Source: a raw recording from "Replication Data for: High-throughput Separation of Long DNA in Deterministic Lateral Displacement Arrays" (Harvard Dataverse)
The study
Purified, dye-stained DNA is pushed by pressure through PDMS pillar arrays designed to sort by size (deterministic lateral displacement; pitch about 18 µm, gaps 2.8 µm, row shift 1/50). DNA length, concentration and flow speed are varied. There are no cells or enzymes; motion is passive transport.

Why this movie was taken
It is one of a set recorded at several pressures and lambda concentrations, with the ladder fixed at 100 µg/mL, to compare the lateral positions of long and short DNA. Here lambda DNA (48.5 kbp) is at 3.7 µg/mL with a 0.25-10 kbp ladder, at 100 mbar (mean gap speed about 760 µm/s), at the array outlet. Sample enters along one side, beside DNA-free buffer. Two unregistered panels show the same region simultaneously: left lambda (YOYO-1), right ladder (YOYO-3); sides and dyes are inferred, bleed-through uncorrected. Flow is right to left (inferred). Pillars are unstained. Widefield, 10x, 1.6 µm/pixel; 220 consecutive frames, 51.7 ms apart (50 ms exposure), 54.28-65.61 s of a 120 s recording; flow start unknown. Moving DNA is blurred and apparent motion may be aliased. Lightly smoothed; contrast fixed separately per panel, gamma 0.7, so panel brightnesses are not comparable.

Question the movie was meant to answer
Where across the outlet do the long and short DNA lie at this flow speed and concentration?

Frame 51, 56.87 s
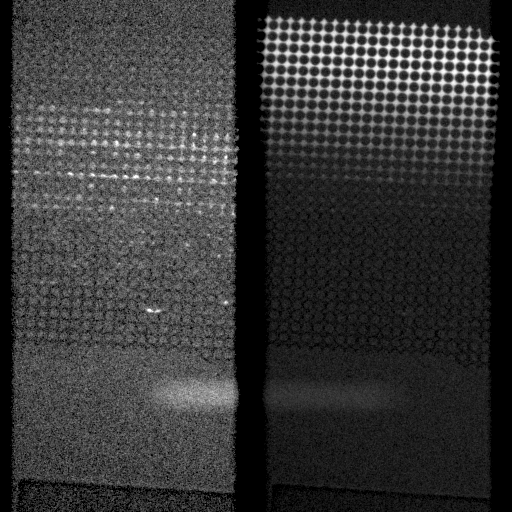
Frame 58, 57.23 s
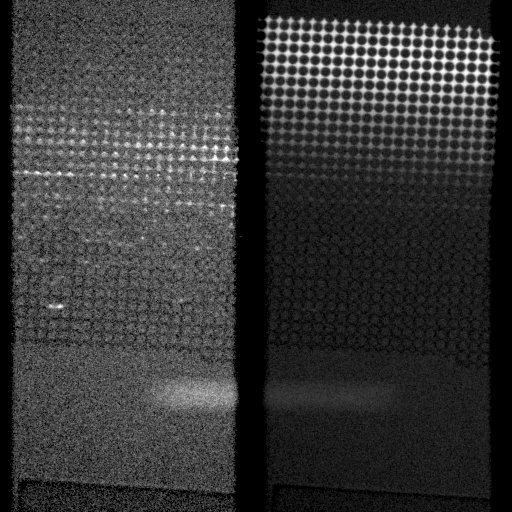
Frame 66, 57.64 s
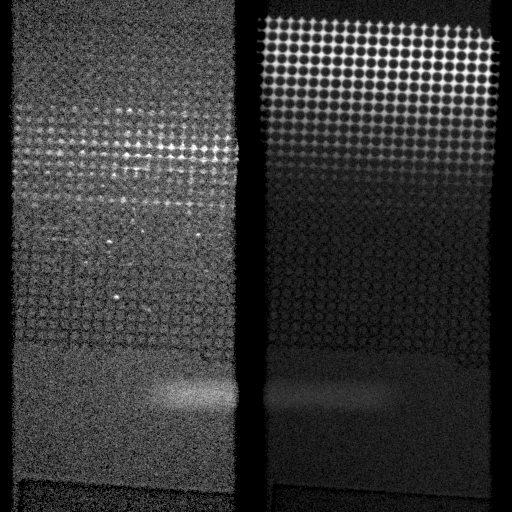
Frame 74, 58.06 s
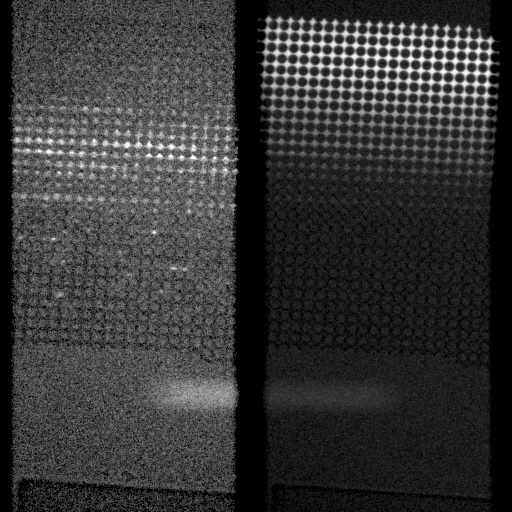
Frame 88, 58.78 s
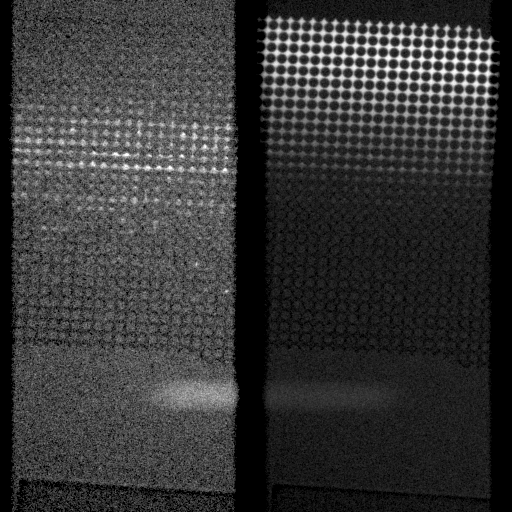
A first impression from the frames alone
Sideways slip of lambda is one-way and close to the cross-row flow the array geometry predicts. Seen: lambda objects stop beside one pillar column and slip toward the sample side at about 10-40 µm/s. Of 24 held objects counted, 19 slipped this way and none clearly slipped back. Two continued in the next row (by 57.23 and 61.37 s). The background gives a gap speed of about 760 µm/s and a row shift of 1/50. Inference: if mean flow follows the channel and the lateral gaps resemble the main gaps, flux continuity gives a mean cross-row speed of about 760/50 = 15 µm/s, faster at mid-gap. The slip could then be plain advection of a coil caught by the small stream that crosses rows at each pillar, so sticking, diffusion or DNA-DNA forces are not required. Slips of 25-40 µm/s are somewhat fast for this estimate and could expose extra lateral flow. Each step costs one row, so the capture chance per pillar could set where the lambda band ends.

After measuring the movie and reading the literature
Held DNA drifts with the array's cross-row stream
In one movie, 61 of 77 DNA objects held between successive pillars drifted toward the sample side and only 1 drifted back, at about 20 micrometres per second, which is near the speed expected of the small stream that tilted pillar rows send from row to row, although no inert tracer was there to prove it.

What could not be tested comes first. No inert tracer, no second row shift and no dilute movie at another low pressure were available, so the claim that held lambda moves exactly with the fluid is inferred.

In a sorting array of this kind the pillar rows are tilted against the channel, so at every pillar a small part of the stream leaves its row through the space between that pillar and the next. The first reader proposed that lambda molecules pausing there are carried by this stream.

The observation holds in this movie. Of 77 held objects, 61 slipped toward the sample side, one slipped back and 15 hardly moved; the 61 lie at 38 sites. Shuffled frames show no bias. Looser linking adds backward links, up to 25 against 103, but the shuffled control then gives 32 backward. Objects seen for only three frames mostly do not move, so the share of held objects that slip depends on the duration rule.

The size and shape of the motion fit advection. Median speed is 21 um/s, with 28 near mid-track and less at both ends. Geometry gives 15 um/s on average in the gap and about 25 at its middle. The row tilt is close to one in fifty in four of four movies, with the right sign. In two movies of concentrated lambda, a lag correlation in the same gaps gives 21-23 um/s at 100 mbar and 4-5 at 10 mbar. The ratio is 5.7 [2.1-10.4] in one panel and 4.4 [3.5-6.2] in the other, against 6.2 for the gap speeds. Speed falls with pressure, therefore; strict proportionality is not shown.

Several results went the other way or stayed open. The automatic test for molecules continuing in the next row was weak, although one clear case is visible. Blur leaks some signal onto the pillars. Held objects are missing from the downstream third (0 of 61), and one panel at 100 mbar shows faster cross flow upstream, but the 10 mbar right panel does not and a wall-step model failed. That unevenness is only a suggestion. Whether captures set where the lambda band ends is untested.

The source paper, in the passages read, plots outlet distributions and mentions zig-zag motion, not these slips. The nearest paper opened, PMC12177873, treats the same mechanism in theory. What remains new is a direct count and speed of DNA crossing rows: a clean view of a known process, in which sticking or DNA-DNA forces are not required.

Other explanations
Sticking or hooking and creeping along a pillar: about 8%. For: 15 of 77 objects hardly moved, and up to 6 slips recur at one site. Against: mid-track speed maximum, slower at lower pressure.
Diffusion: <1%. Against: 61:1; a lambda coil diffuses about 1 um in 0.3 s (established) against 4-9 um seen.
Extra lateral or viscoelastic flow as an addition: about 15%. For: mid-track 28 and dense upstream 31 um/s exceed the 15 um/s mean. Against: the gap profile covers most of it. Dead-zone vortices are known in concentrated DNA at higher flow.
Aliasing or linking errors: <3% for the one-way bias. Against: shuffled frames lose it and tracks lie off the row channels.
DNA-DNA forces: not required, <3%. Seen at 3.7 ug/mL; they could matter in the dense movies.
Optics as the cause of missing held objects at left: about 30% for that part only. For: the bright tail of spots is lower at left (90th percentile 70 against 86-88).

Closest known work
Nearest opened: PMC12177873 (passages), theory of slanted pillar lattices: subcritical particles zig-zag, critical ones take intermediate angles. Same mechanism; no DNA and no measured cross-row speed. It says wall effects vanish within about a cell in wide arrays, which goes against our position-dependence idea.
PMC9611613 (passages): same data; outlet positions, not row crossing.
PMC11506467 (passages): walls disturb DLD streamlines near the boundary; 50-um posts, cells.
PMC10893274 (passages): same group; concentrated DNA gathers and sheds in vortices between pillars; 400 ug/mL, other regime.
PMC6915452 (abstract only): microPIV of DLD flow.
Left as new: a direct count and speed of DNA crossing rows in the lateral gap, in one dilute movie. The mechanism is textbook.

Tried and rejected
Semblance with zero-lag correlation gave implausible 80 um/s values, so antisymmetric lags were used. In the main movie the gap correlation is noisy and, at x<90, shows no clear direction. The wall-step model failed. The release test was weak. A control moved onto the pillars still scored 0.025 against 0.091 at 100 mbar (10.5 um/s), so blur leaks between sites. Loose linking raised backward counts to 25 of 128 movers, close to the shuffled level for backward ones.
Could processing produce it? The file holds consecutive raw frames, lightly smoothed; temporal-median subtraction and fixed contrast cannot give a direction, and shuffling removes it. The 11-s excerpt limits how many slips were seen; they occur throughout (22, 12, 16, 11 per quarter). The two panels are two-dimensional projections, so depth in the channel is unknown and adds spread to speed.
One script failed on syntax.

